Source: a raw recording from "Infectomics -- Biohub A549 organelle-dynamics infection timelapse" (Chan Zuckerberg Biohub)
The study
Live A549 human lung adenocarcinoma cells carrying a fluorescent organelle reporter are imaged in 3D over time on Mantis, a label-free and light-sheet microscope, either uninfected or infected with Zika or dengue virus. With this marker, 12 uninfected and 12 dengue (MOI 5) fields are listed.

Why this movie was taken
It is one field of an uninfected control well (A4; no virus or vehicle added), part of a collection made to compare organelles with and without infection. Nobody chose it for what it shows. Top: green = TOMM20 (mitochondria), magenta = mCherry viral infection sensor. From general knowledge, not the record, such sensors are anchored in the endoplasmic reticulum and enter the nucleus once the viral protease cuts them. Bottom: label-free phase, same field, one plane. 32 frames, 24.9 min apart, from 5 h to 17.88 h after the other wells were infected (assuming the archive's clock marks the first frame); 0.168 µm per pixel. Frames 5-6, 8, 24 and 27 are empty (black). Fluorescence is a projection that may not span the whole cell depth, shown with gamma 0.7; the brightest parts can saturate. Bleaching, drift and focus are uncorrected. Fields of one well may overlap.

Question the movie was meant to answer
Without virus, how do the mitochondria, the sensor's location and brightness, and the cells' shape and position behave over these hours?

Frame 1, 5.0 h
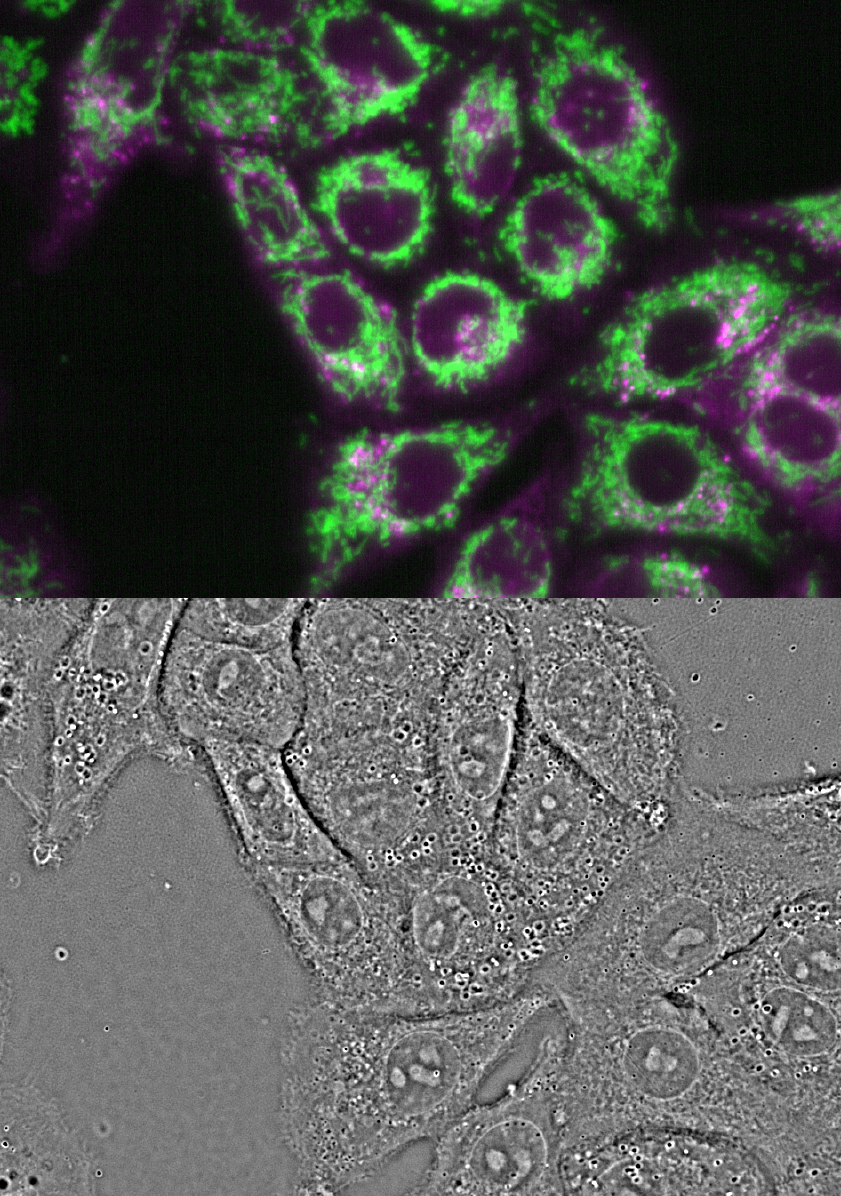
These A549 cells, an epithelial line derived from lung adenocarcinoma, grow as a cohesive island beside open substrate. TOMM20, a receptor of the outer-membrane import machinery, outlines their mitochondria, which normally fuse, divide and travel along microtubules. The mCherry sensor should stay tethered to the ER until a viral protease frees it to enter the nucleus. With no virus here, the field tests how much these features drift through ordinary growth, migration and division.

The cells look healthy and nearly all are in interphase: phase shows intact nuclear outlines with prominent nucleoli, and no cell is rounded for mitosis. One cell at the outer edge differs, with an intact outline but a grainy nucleus lacking distinct nucleoli, so it may be in late G2 or early prophase. Mitochondria crowd around the nuclei and thin out toward the periphery. Some inner cells pack them into a dense collar, while a narrow cell at the free edge has long filaments crossing its nuclear area, probably above or below the nucleus. Their networks are not broadly fragmented.

The sensor concentrates in juxtanuclear puncta, perhaps Golgi or lysosomes holding acid-resistant mCherry, over a weak haze. Many nuclei already carry a dim signal, which could be out-of-plane ER or some untethered sensor, so faint nuclear signal alone cannot mean infection. Small refractile granules, possibly lipid droplets or lamellar bodies, are abundant in some cells and sparse in others.

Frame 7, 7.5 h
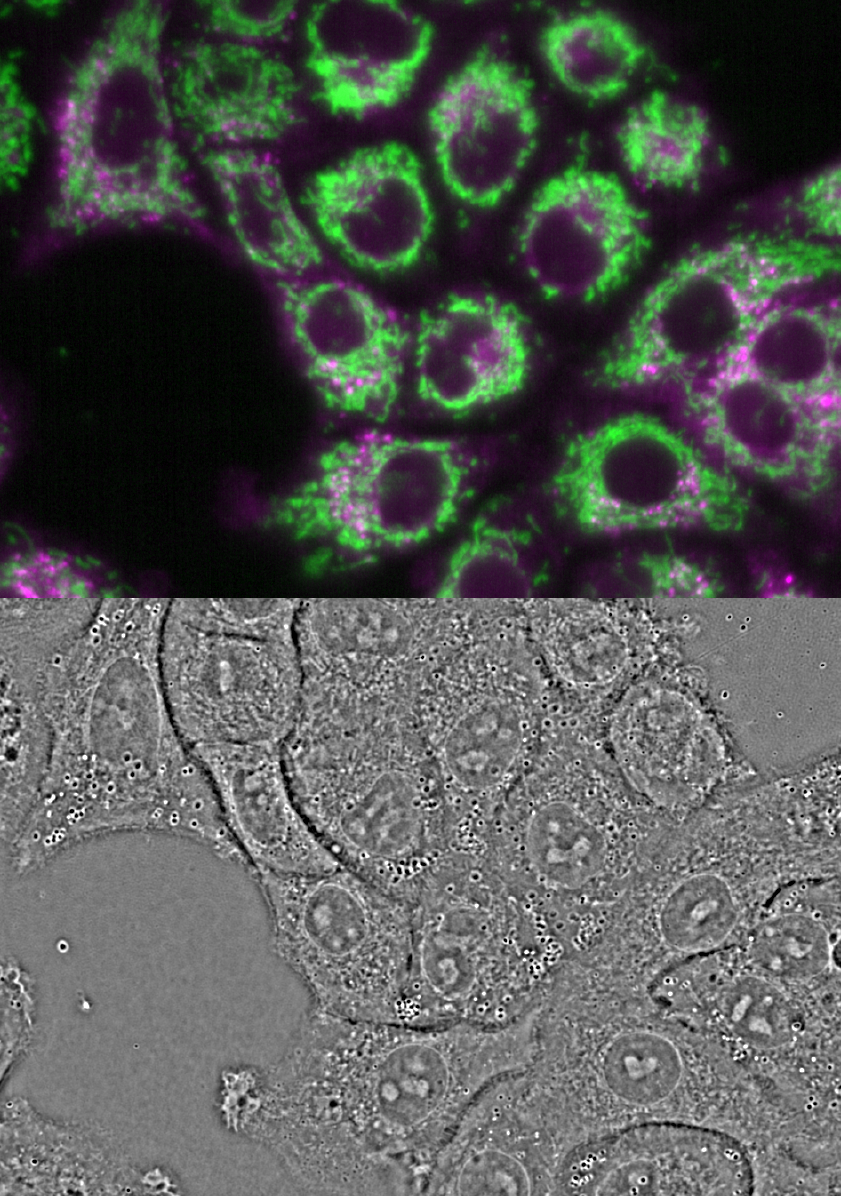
The outer-edge cell with the grainy nucleus has divided, so this uninfected culture is cycling. It rounded by 5.4 h, with mitochondria spread through its body, and had become two rounded daughters by 5.8 h, one of them blebbing strongly. Blebs at the poles are common in cytokinesis, where in other cells they release pressure raised by the contracting ring (PMC6933522). Both daughters inherited mitochondria and sensor. They are respreading unevenly: one is flat with visible nucleoli, while its sister stays more compact, with mitochondria bunched over its centre.

Elsewhere, cells close open substrate. The cell beside the bay replaces its narrow tail with a broad, concave lamella, and neighbours below seal a slit between them, probably by actin-driven spreading.

Non-dividing cells rearrange their mitochondrial collars but keep dense networks. Their sensor remains largely juxtanuclear, with no clear nuclear accumulation, as expected without viral protease.

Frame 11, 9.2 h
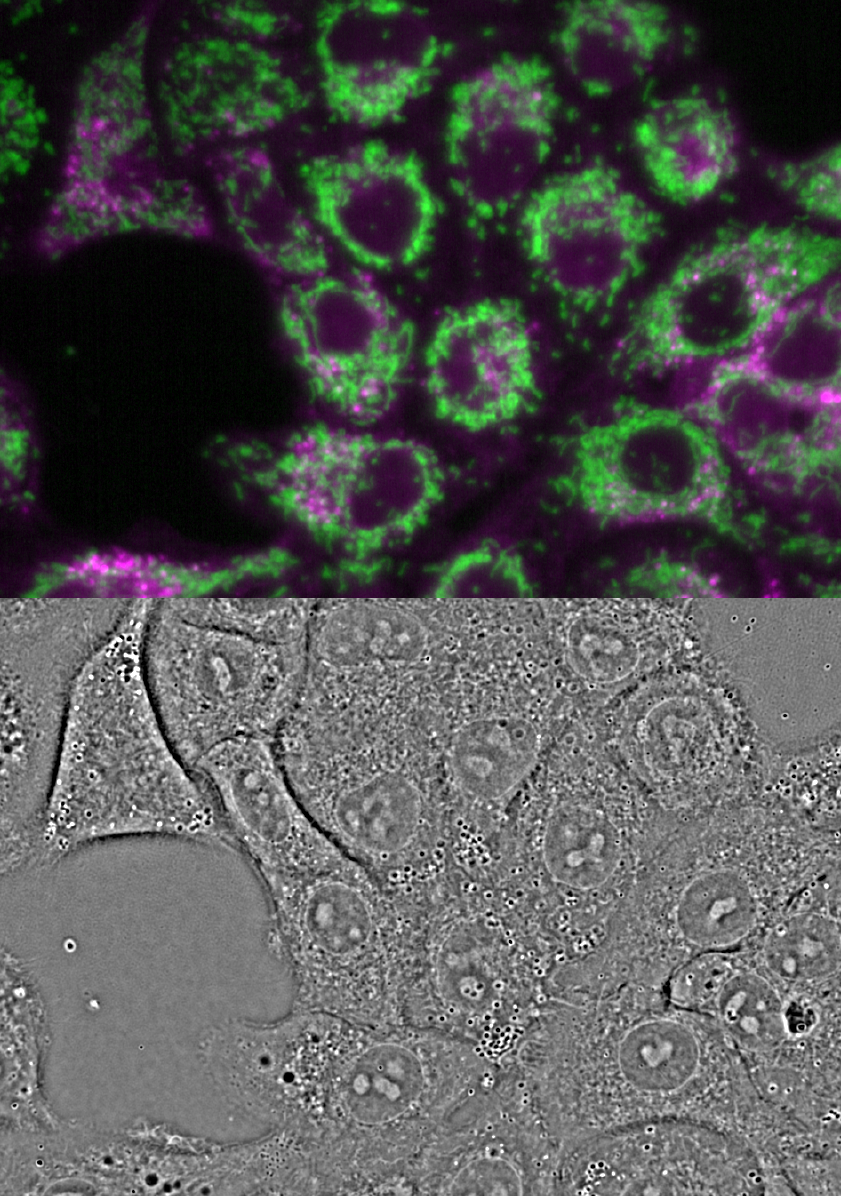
The cell above the bay has abruptly stopped spreading and is probably entering mitosis. It was flat, with a clear oval nucleus, through 8.7 h; by 9.2 h it is a thick-edged triangle. Its nuclear outline is gone, and mitochondria have moved over much of the former nuclear area, leaving a mitochondria-poor pocket with smooth sensor signal where the spindle or chromosomes might lie. Envelope breakdown with cortical rounding would explain this, and its weak nucleoli at 7.5 h fit approaching prophase. Simple contraction is still possible, since no chromosomes are resolved.

Below it, another cell pushes its ruffled tip about 8 µm into the bay between 8.3 and 8.7 h, carrying mitochondria forward. By 9.2 h the ruffle has flattened into a thin lamella and the tip has pulled back about 5 µm, so protrusion is still tentative. Round, low-density vacuoles appear behind this edge, perhaps macropinosomes taken in by ruffling. A cell along the lower shore stretches, carrying mitochondria into its extension. The compact daughter flattens, revealing a nuclear outline and nucleoli.

Interphase cells show more separate mitochondria outside their collars and over nuclei, but the field-wide change may be focus rather than fragmentation. Their sensor remains juxtanuclear.

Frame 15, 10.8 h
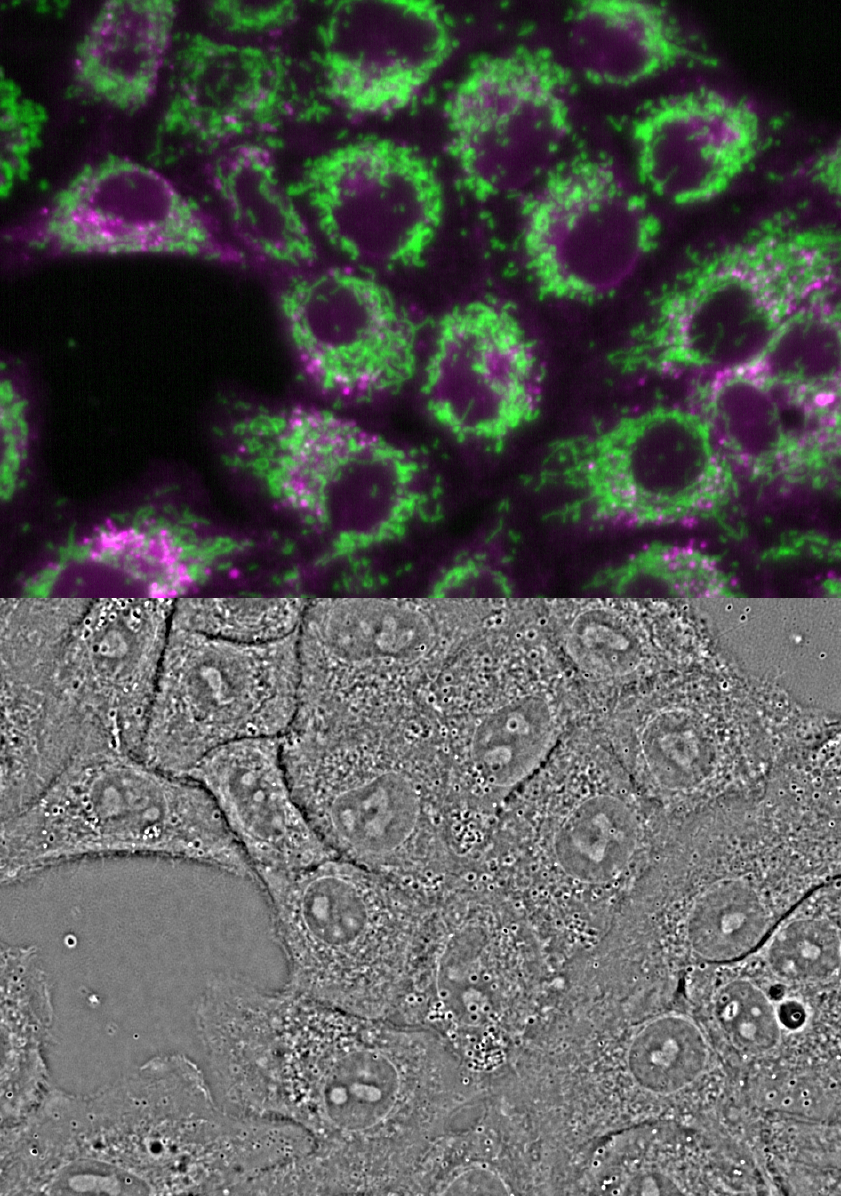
The cell above the bay was indeed entering mitosis: it has completed division, and both daughters have returned to interphase shape. Two touching round daughters are present by 9.6 h, so envelope loss through cleavage took under about 50 minutes. Thin retraction fibres trail from the lower daughter; in other cells such fibres guide respreading, and this daughter reoccupies its mother's shoreline by 10.0 h. Both inherit mitochondria and sensor. In the lower daughter, mitochondria and sensor clear from the nuclear area by 10.0 h, and nucleoli are distinct by 10.8 h, implying the envelope has reformed and ribosomal transcription has probably resumed. Its sensor gathers between nucleus and bay, with no strong nuclear accumulation.

The cell on the bay's lower flank ruffles and pushes a protrusion outward, carrying mitochondria forward by 10.4 h, then partly withdraws it by 10.8 h. The sensor-rich cell below it broadens a ruffled lamella into the bay.

Other interphase cells only reshuffle their mitochondria; clear filaments persist, arguing against progressive fragmentation.

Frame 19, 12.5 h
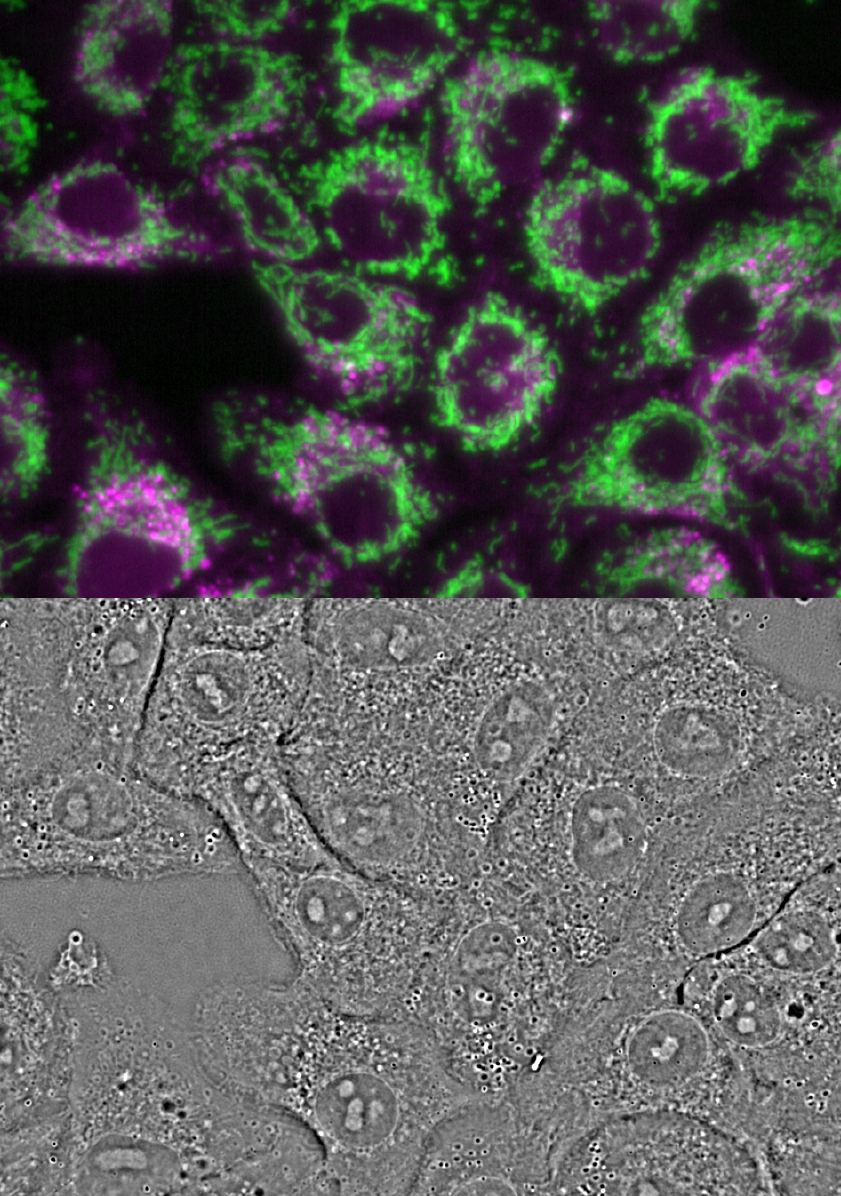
The sensor-rich cell below the bay turns its earlier ruffling into directed spreading. The tip of its lamella advances roughly 25 µm into open substrate, much farther than the rest of its front, with ruffles at the edge by 11.2 h and again at the tip at 12.5 h. Mitochondria first reach sideways, but by 12.5 h that extension has shortened and they fan toward the new front. Juxtanuclear sensor lies between nucleus and lamella. Actin probably drives the protrusion while reoriented microtubules redirect the organelles; an accompanying Golgi or centrosome shift is a guess.

A non-dividing cell on the bay's inner shore, next to the narrow cell, stretches along the edge, and its mitochondria become long, looping tubules by 12.1 h. Stretching along microtubules or fusion could explain this, although flattening and focus also make tubules easier to resolve. The lower daughter of the second division, on the shore above, keeps a compact sensor-rich collar and shifts its nucleus about 6 µm along the edge, away from this cell.

No new division appears, and despite this remodelling no nucleus gains strong sensor signal. The bright puncta therefore reflect uninfected variation.

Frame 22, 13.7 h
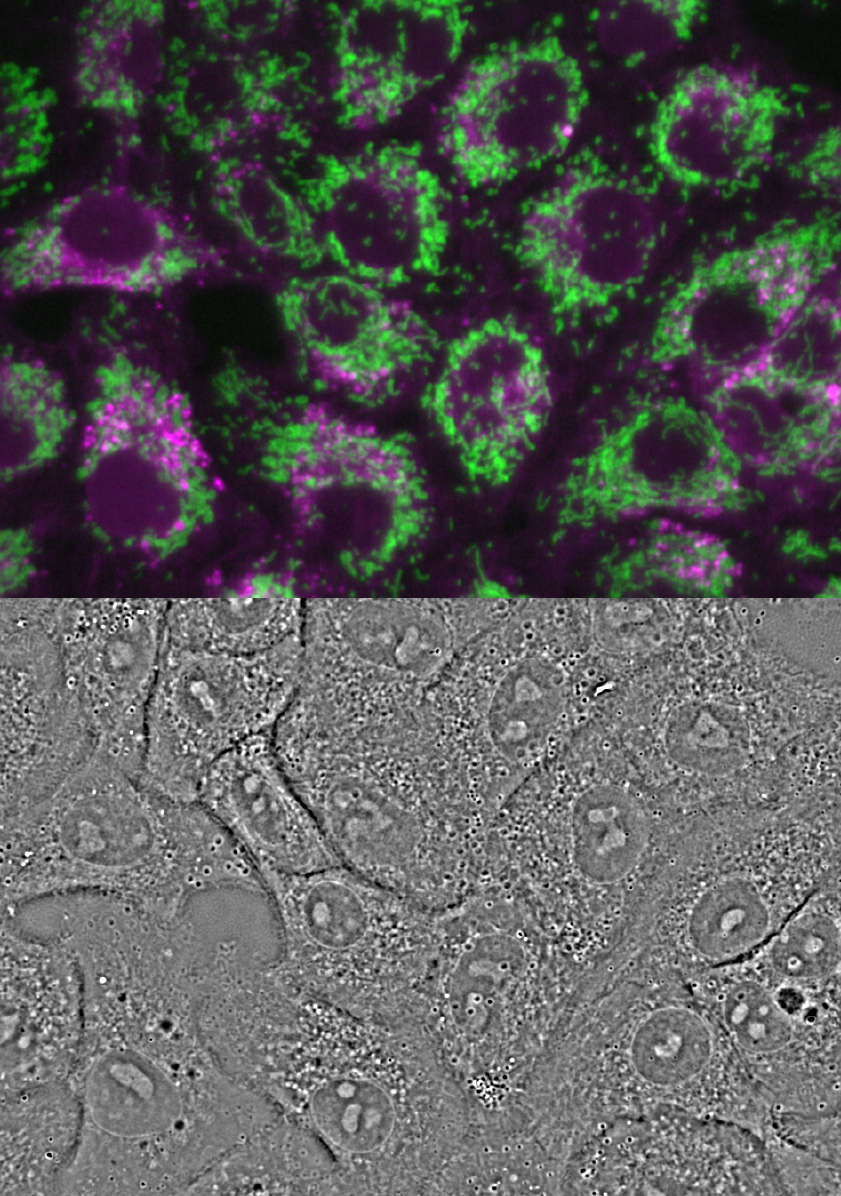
The sensor-rich cell completes its migration across the bay, dividing the open substrate into two concave pockets. Its ruffled lamella crosses most of the gap by 12.9 h and meets the opposite shore by 13.3 h; afterward the contact mostly holds. The nucleus follows, moving about 10 µm forward over the interval while a nearby nucleus barely shifts. This makes the advance true cell migration, probably combining actin-driven protrusion, adhesion and rear contraction. A few mitochondria enter the lamella by 12.9 h, and more lie near the far shore by 13.7 h. Most mitochondria and the sensor puncta remain around or ahead of the nucleus.

The non-dividing cell on the inner shore withdraws its narrow shoreline extension after 12.9 h. Its mitochondria gather into a shorter, rounder collar, with some loops remaining, so its earlier long tubules probably reflected stretching at least as much as fusion. The lower daughter on the shore above moves its nucleus toward the bay as the migrating cell reaches it.

No cell visibly divides. A dim nuclear sensor haze remains in migrating and shoreline cells, without strong accumulation, so migration does not mimic the infection readout here.

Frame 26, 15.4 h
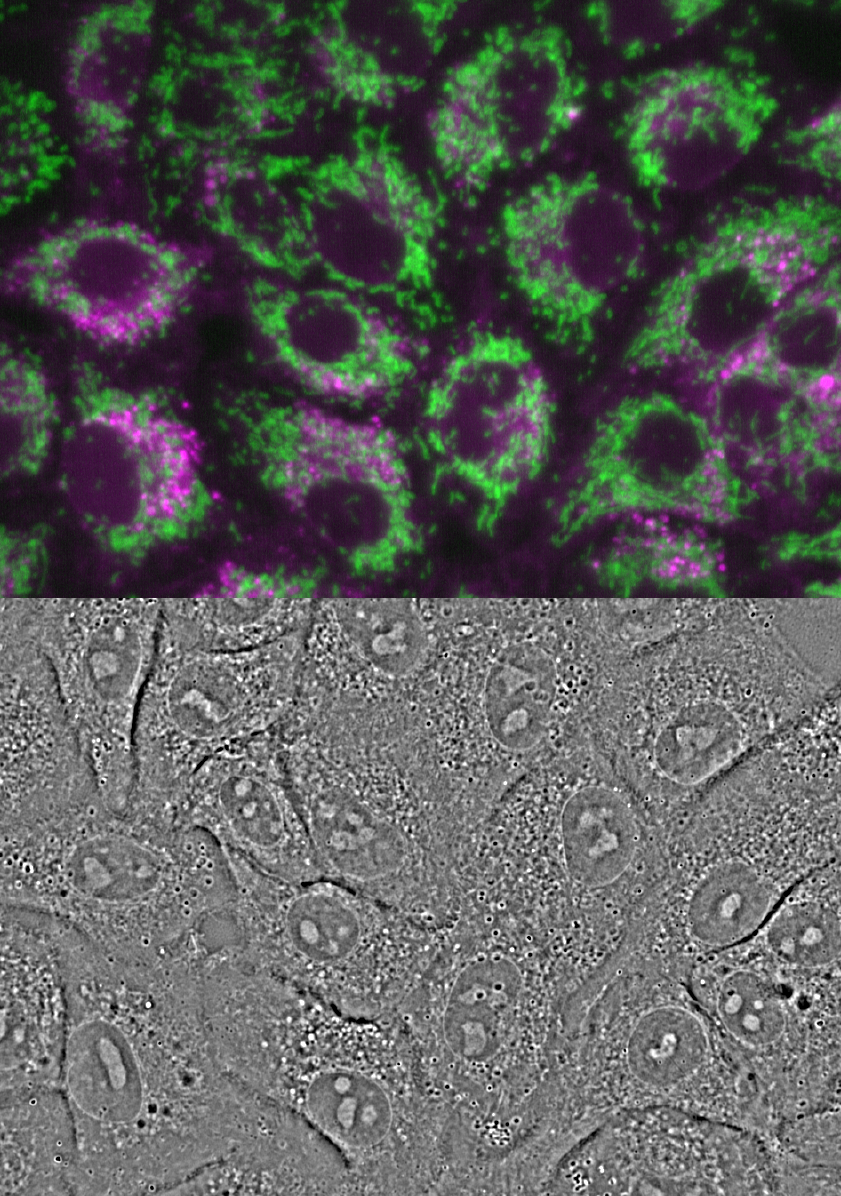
The cells around the bay are sealing the last open substrate within the island, from both sides. The left pocket narrows to about 8 µm by 14.1 h and to a sliver along the upper cell's edge by 15.0 h. The right one contracts from roughly 15 µm across at 13.7 h to a round gap of about 7 µm at 15.4 h. Surrounding lamellae probably crawl inward, while the smooth concave rim suggests tension from cortical actomyosin, though actin is unlabelled.

The sensor-rich lower daughter of the second division, on the upper shore, joins in: its nucleus moves about 5 µm toward the closing space, and its puncta gather on that side. In the migrating cell below, the nucleus shifts sideways, mostly after 14.1 h, leaving the puncta beside it rather than ahead. Contact with the far shore may have ended its forward polarity, as in contact inhibition of locomotion.

Mitochondria vanish from above several nuclei at 15.0 h and partly return at 15.4 h, which fits focal change better than remodelling. No cell visibly divides, and nuclear sensor stays dim.

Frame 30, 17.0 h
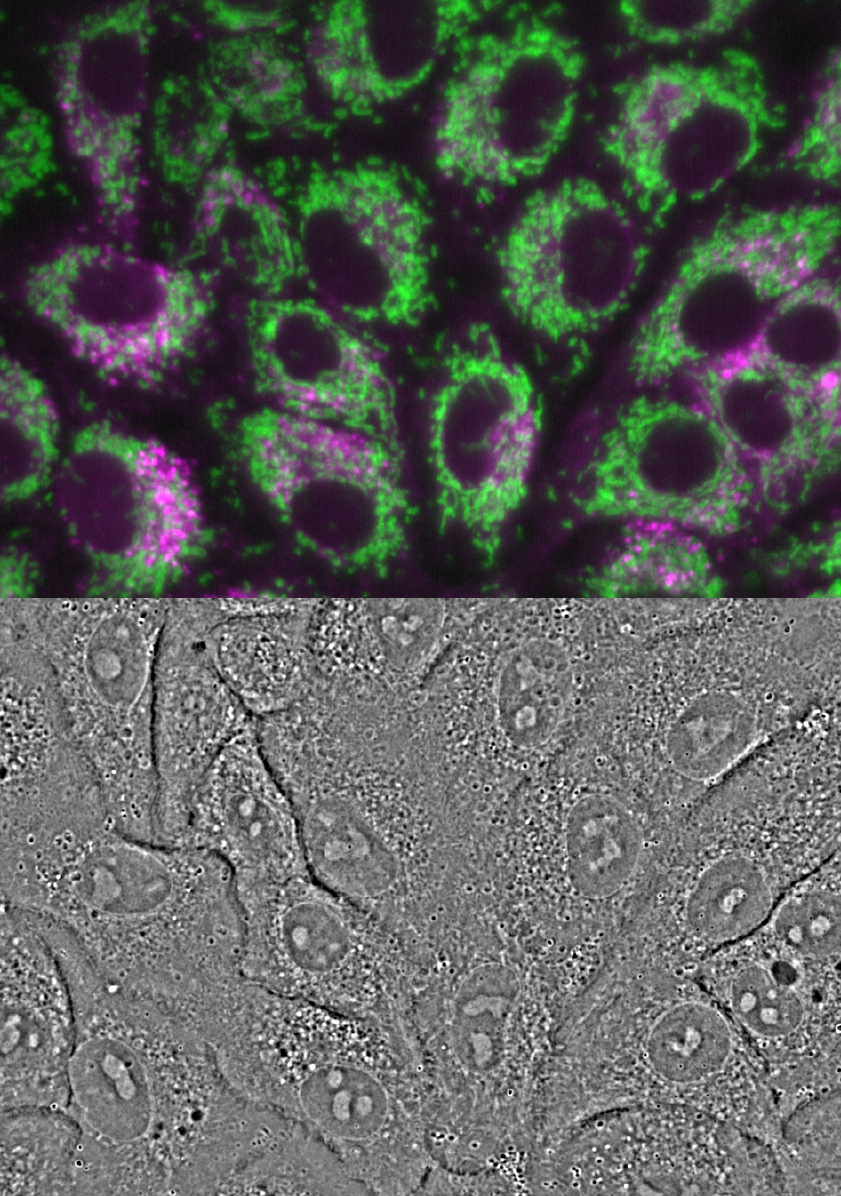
Another cell in the upper part of the island divides, so cycling continues even as the island becomes nearly confluent. Its nucleus and nucleoli are still visible at 15.4 h. By 16.2 h it has become a near-sphere about 22 by 19 µm, which fits nuclear envelope breakdown and cortical tension raised by actomyosin. Cleavage yields two rounded daughters by 16.6 h, and one has spread into a flat sheet by 17.0 h while its sister stays compact, an asymmetry also seen after the first division. Both contain mitochondria, still blurred probably because the cells are thick, and neither yet shows its mother's prominent nucleoli, so nuclear rebuilding may be incomplete.

Below them, a narrow neighbour's border, faint at 15.4 h, is dark again by 16.2 h. It looked this thick for most of the earlier hours, so a pull from the dividing cell is possible but not needed to explain it; the cell keeps its nucleoli and mitochondrial tubules.

Lamellae close the last round gap between 15.4 and 16.6 h, leaving a cell-cell border. Sensor remains mostly juxtanuclear, and the daughters show no strong nuclear signal after mitosis.

